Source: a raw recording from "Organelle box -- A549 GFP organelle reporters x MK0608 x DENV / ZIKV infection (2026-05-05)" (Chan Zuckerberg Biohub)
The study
Live A549 human lung adenocarcinoma cells carry one GFP organelle marker and one mCherry virus reporter. Wells combine MK-0608, an inhibitor of viral genome replication, or its solvent DMSO with no infection or infection by dengue (DENV) or Zika (ZIKV) virus.

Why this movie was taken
It is one of 16 fields of well B3, uninfected with 30 µM MK-0608, a control for the drug without virus; uninfected DMSO well B2 is the comparison. Top left: GFP-SEC61B, marking endoplasmic reticulum (ER). Top right: label-free phase, one plane. Bottom left: mCherry pAL40, a DENV infection sensor. Bottom right: merge, GFP green, mCherry magenta. From general knowledge, not the record, such sensors are ER-anchored and enter the nucleus once cut by viral protease. Spinning-disk confocal, 0.353 µm per pixel; four frames at 0, 6, 12 and 18 h after the first. Drug timing is not stated. GFP is a maximum projection that may not span the cells' whole depth. Fluorescence is reduced in size, gamma 0.7, fixed contrast, and may saturate; bleaching, drift and focus are uncorrected. Cells can move, divide or detach unseen between frames. Fields may overlap and are not independent replicates.

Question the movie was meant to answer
Without virus but with MK-0608, do the ER marker, the sensor's distribution, and cell shape or number change over 18 h, and if so how?

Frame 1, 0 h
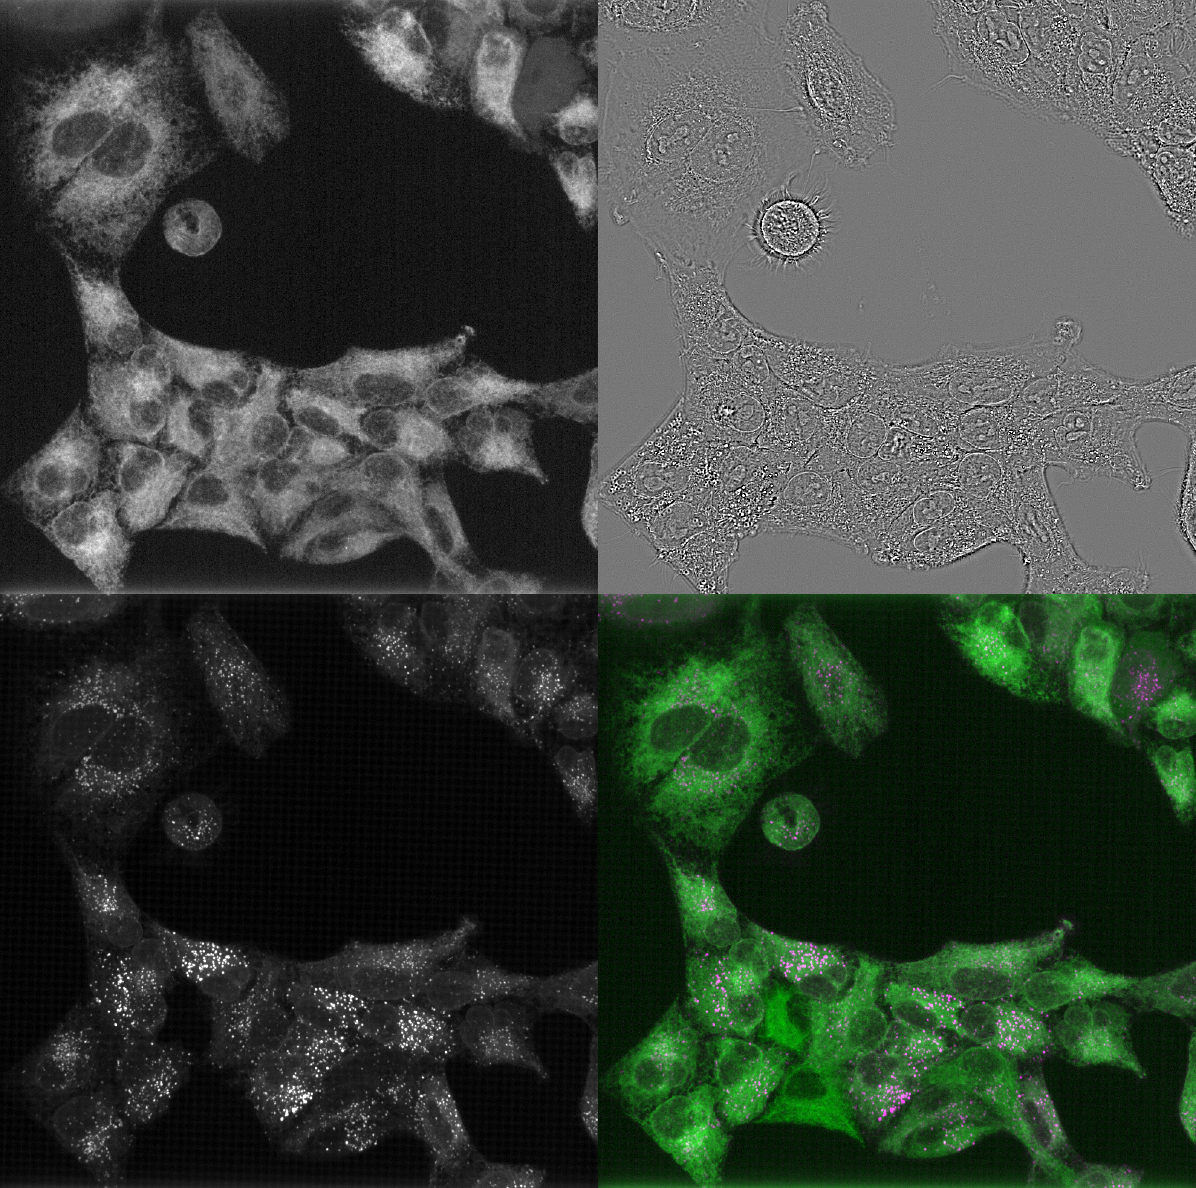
These are A549 lung epithelial cells, whose ER runs from the nuclear envelope to the cell edge. GFP-SEC61B, a subunit of the channel that passes new proteins into the ER, marks it. The sensor should stay anchored to ER membranes until a viral protease frees its mCherry to enter the nucleus, as in a published DENV reporter (PMC9640912). MK-0608, a nucleoside analogue aimed at viral RNA polymerase, has no viral target here, so any drug effect would reflect host toxicity, for example on mitochondrial RNA polymerase, which related 2'-C-methyl nucleotides can stall (PMC3499576).

At this first time point the cells look healthy: most are spread in cohesive islands around open substrate, with ER dense beside the nucleus and lacy in the flattest cells. Sensor signal is faint over the cytoplasm and nuclear rims. Nuclei are dimmer than the perinuclear cytoplasm, though not empty, and do not stand out as they should after cleavage. Bright perinuclear sensor puncta are probably lysosomes or autophagic bodies, since mCherry resists degradation there, though aggregates are possible. Expression varies: two neighbouring cells in the lower island have ordinary GFP but sensor near background, while one GFP-dim cell, and another cut by the field edge, carry many puncta.

One isolated cell has rounded up, held by radiating retraction fibres, with ER excluded from a central slot. It is probably in mitosis, with chromosomes filling the slot. A single frame cannot separate drug effects from normal variation.

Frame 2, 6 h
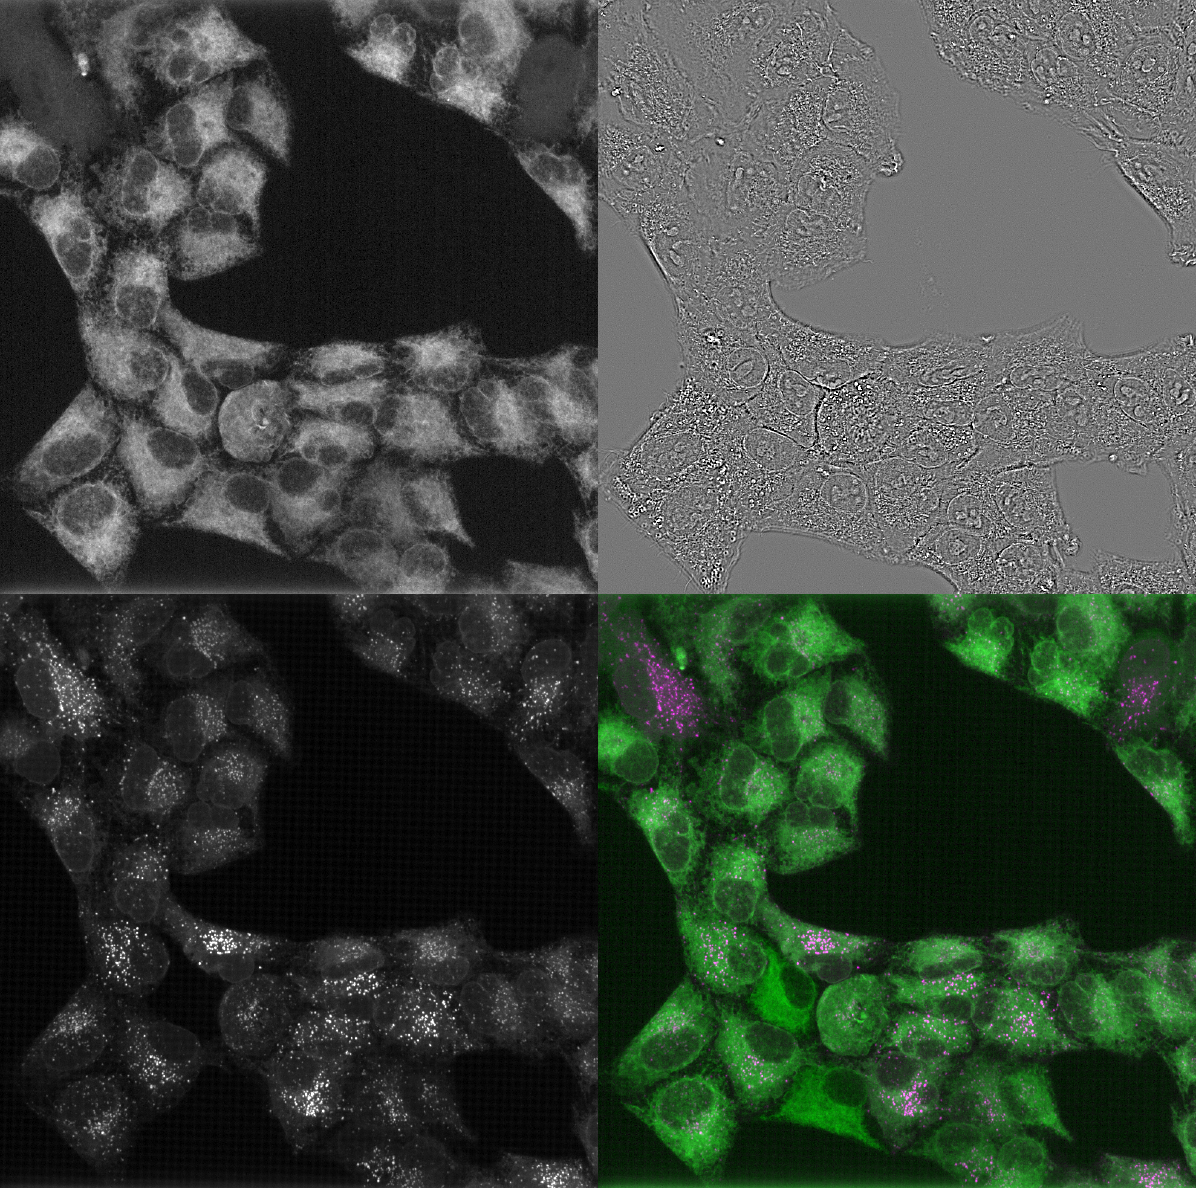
The cells keep moving and probably dividing, so 6 h in this well with MK-0608 has not arrested them; they now cover about 72% of the field, up from 64%. Around ten compact cells now occupy the upper left, where the very large spread cell or pair, the elongated cell and the rounded cell stood. Migration contributed: a GFP-dim, puncta-rich cell, probably the one cut by the field edge at 0 h, has moved into view here. Division could have added the rest. Two neighbours with lobed nuclei near the rounded cell's former place may be its daughters, but no division was caught. Several other cells also have lobed nuclei, which could reflect recent mitotic exit or faulty segregation; some were present at 0 h, so this is not yet a drug effect.

Within the lower island, another cell has rounded and lost its clear nuclear outline, probably on entering mitosis.

The ER elsewhere keeps its dense perinuclear and lacy peripheral organisation. The sensor remains in cytoplasmic puncta and faint membranes, with nuclei dimmer than the cytoplasm around them, so there is no sign of cleavage.

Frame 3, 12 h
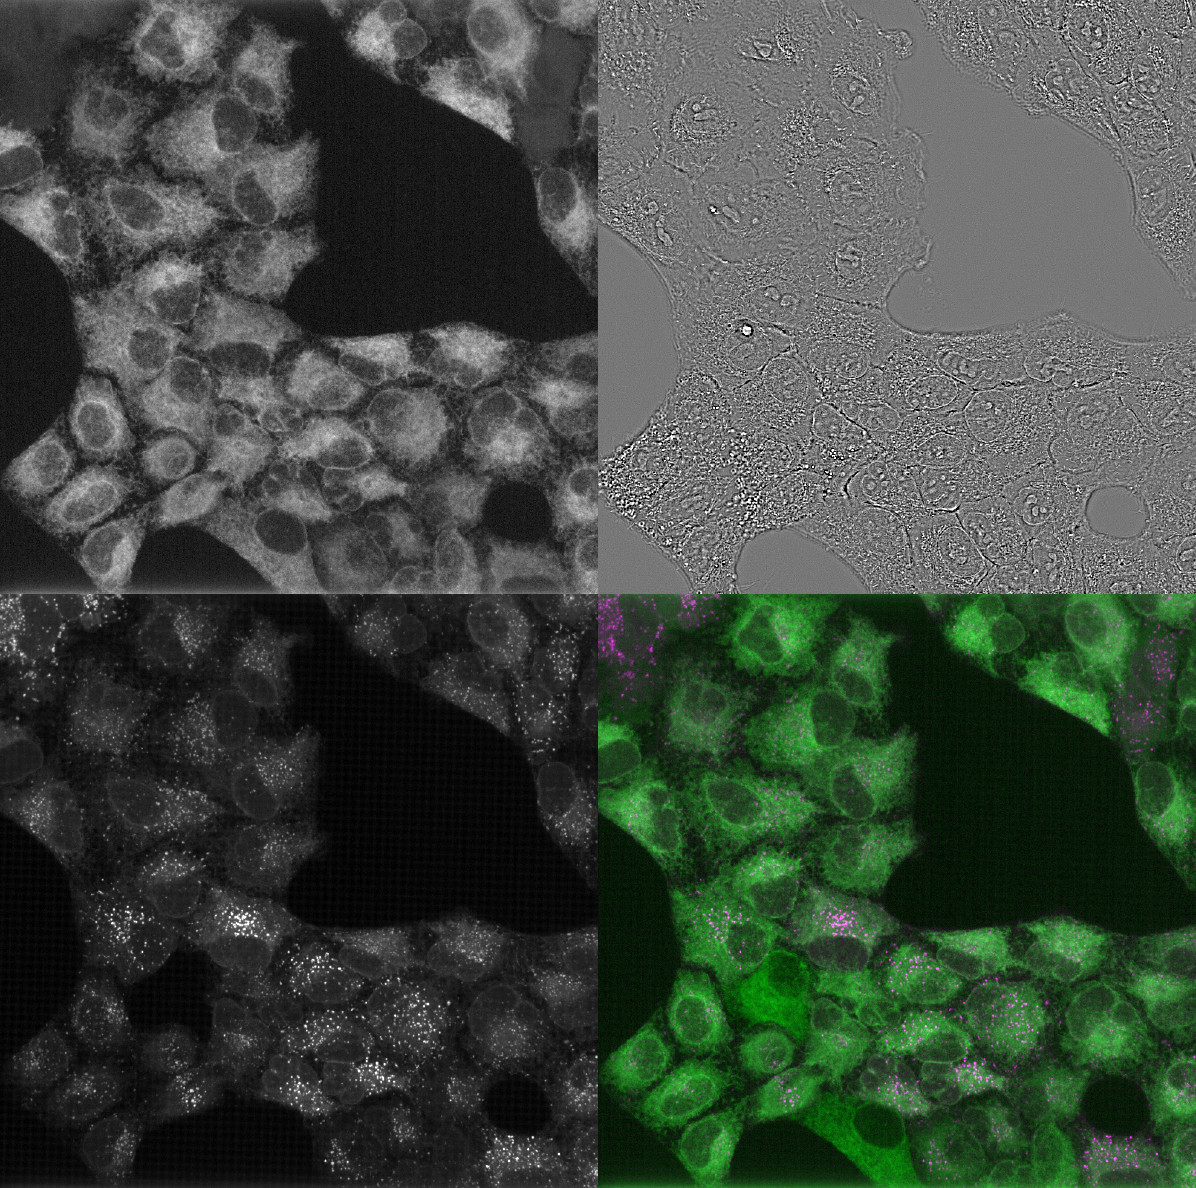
The cells are still proliferating and spreading 12 h into this movie with MK-0608, and now cover about 80% of the field. The clearest new sign of division is at the upper right: the GFP-dim cell, which had a single nucleus and puncta cluster until now, has become two adjoining GFP-dim cells, each with its own nucleus and puncta. They are probably daughters, since both share the unusual lack of GFP. At the lower left, three large cells have been replaced by about six smaller ones, as expected if all three divided unseen, though inward migration is possible. The rounded cell in the lower island is gone. Cells with small or multilobed nuclei now lie around its former place, so it probably finished mitosis and flattened, but its daughters cannot be identified. Such nuclei could mean imperfect segregation, but lobed nuclei also occur in the DMSO well, so their presence alone does not point to the drug.

The upper island has advanced into the open substrate behind ruffled edges, probably actin-driven lamellipodia, while the lower-right gap has shrunk to a small round hole as surrounding cells fill it.

The ER remains dense around nuclei and lacy outward. Sensor puncta remain cytoplasmic and nuclei stay dimmer than the perinuclear cytoplasm. The two sensor-poor cells persist with ordinary GFP, suggesting stable expression differences rather than loss during the movie.

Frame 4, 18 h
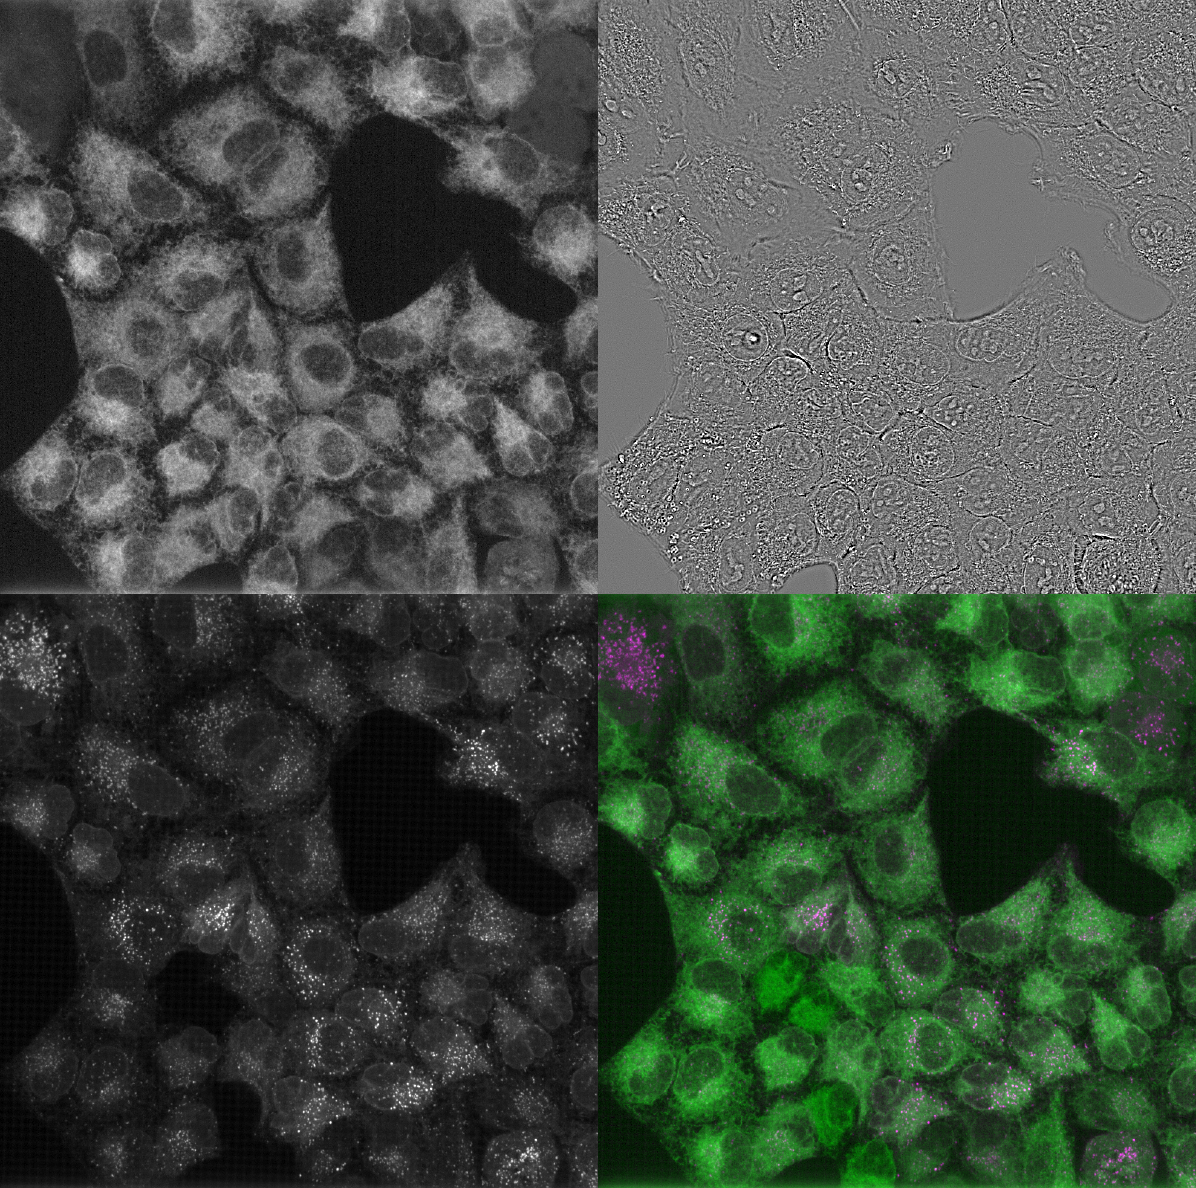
The cells closed much of the remaining open substrate by advancing and probably dividing, so 18 h here with MK-0608 has not stopped either. They now cover about 91% of the field: the two islands have joined above a much smaller gap, and cells have filled the small lower-right hole. At the lower right another cell has rounded up, with no clear nuclear outline and a refractile edge, so cells are probably still entering mitosis.

The sensor-poor cells give strong evidence for completed division: where each of two lay at 12 h, two smaller sensor-poor cells now sit side by side. They are probably daughters that inherited low sensor expression. The puncta-rich cell by the gap has also become a probable daughter pair.

Lobed nuclei persist, and one pair of pressed-together nuclei could be a binucleate cell or two neighbours; both forms also occur in the DMSO well. The ER stays dense around nuclei and lacy outward, and sensor puncta remain cytoplasmic. Overall, cell number and cover rose, with no evident ER collapse or sensor cleavage. DMSO fields filled their open substrate over the same 18 h to a similar degree, from about 60% to 83–88%, so no gross block to growth shows here; subtler effects on division rate or nuclei would need counts in both wells.

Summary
These A549 cells form an adhesive, proliferating epithelial population. GFP-SEC61B marks their ER, and the sensor, probably ER-anchored, should stay out of nuclei without viral protease. At 0 h the cells sat in islands around open substrate, and an isolated cell had rounded up, probably in mitosis. By 6 h several compact cells occupied the area of the large spread cells, at least one having moved in from the field edge, and another cell had rounded up within the lower island. By 12 h that round cell was gone, a GFP-dim cell at the upper right had become two, about six smaller cells stood where three large ones had been, and the upper island was advancing behind ruffled edges. By 18 h the islands had joined around a much smaller gap, cells had filled the lower-right hole, and a further cell had rounded up there, probably for mitosis. Two sensor-poor cells had become two pairs. These pairs and the GFP-dim pair are the best evidence for division. Throughout, ER stayed dense around nuclei and lacy outward, while sensor remained in cytoplasmic puncta and faint membranes.

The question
The movie answers this partly. All four frames show ER with the same basic organisation and sensor with no obvious move into nuclei, so neither drug nor growth produced a false infection signal here. Cells covered about 64% of the field at 0 h and 91% at 18 h, while hand counts of nuclei rose from roughly 40 to 60. Mean area per nucleus therefore changed little; cells became smaller locally, at the upper left by 6 h and the lower left by 12 h, rather than everywhere. Division and migration cannot be fully separated at 6 h spacing. The brightest sensor puncta weakened while the diffuse signal rose slightly, but three DMSO fields did the same, so this need not be a drug effect; dilution, bleaching or focus could explain the fading. Those DMSO fields went from about 60% to 83–88% cover, and two other drug fields from 56% to 83% and 51% to 68%. This argues against a gross block to growth. With one well per condition, it cannot exclude a modest slowing or a change in how common lobed nuclei are, and the unknown drug timing leaves earlier effects open.

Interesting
1. Cells seem to lose either reporter independently and pass that state on. Two neighbouring sensor-poor cells each became a pair between 12 and 18 h, so they may be sisters from one silenced clone. At the upper right, one GFP-dim cell with a single nucleus at 0 and 6 h became two by 12 h. Sensor-poor and GFP-dim cells also occur in DMSO, so the drug is not needed. Inheritance is likely, clonal origin a guess; sorting, regrowth and transgene sequencing would test it.

2. The puncta-rich cell beside the gap at 12 h became a probable pair at 18 h, with more bright puncta in one cell. Daughters may inherit lysosomes or aggregates unequally. Confidence is low; image every 10 minutes with a lysosome dye.

3. Lobed nuclei persist from 0 to 18 h, and one cell may be binucleate at 18 h. DMSO fields contain both forms, which favours A549's usual variation over a drug effect, though their frequency was not compared. A DNA marker and blinded counts in both wells would test it.

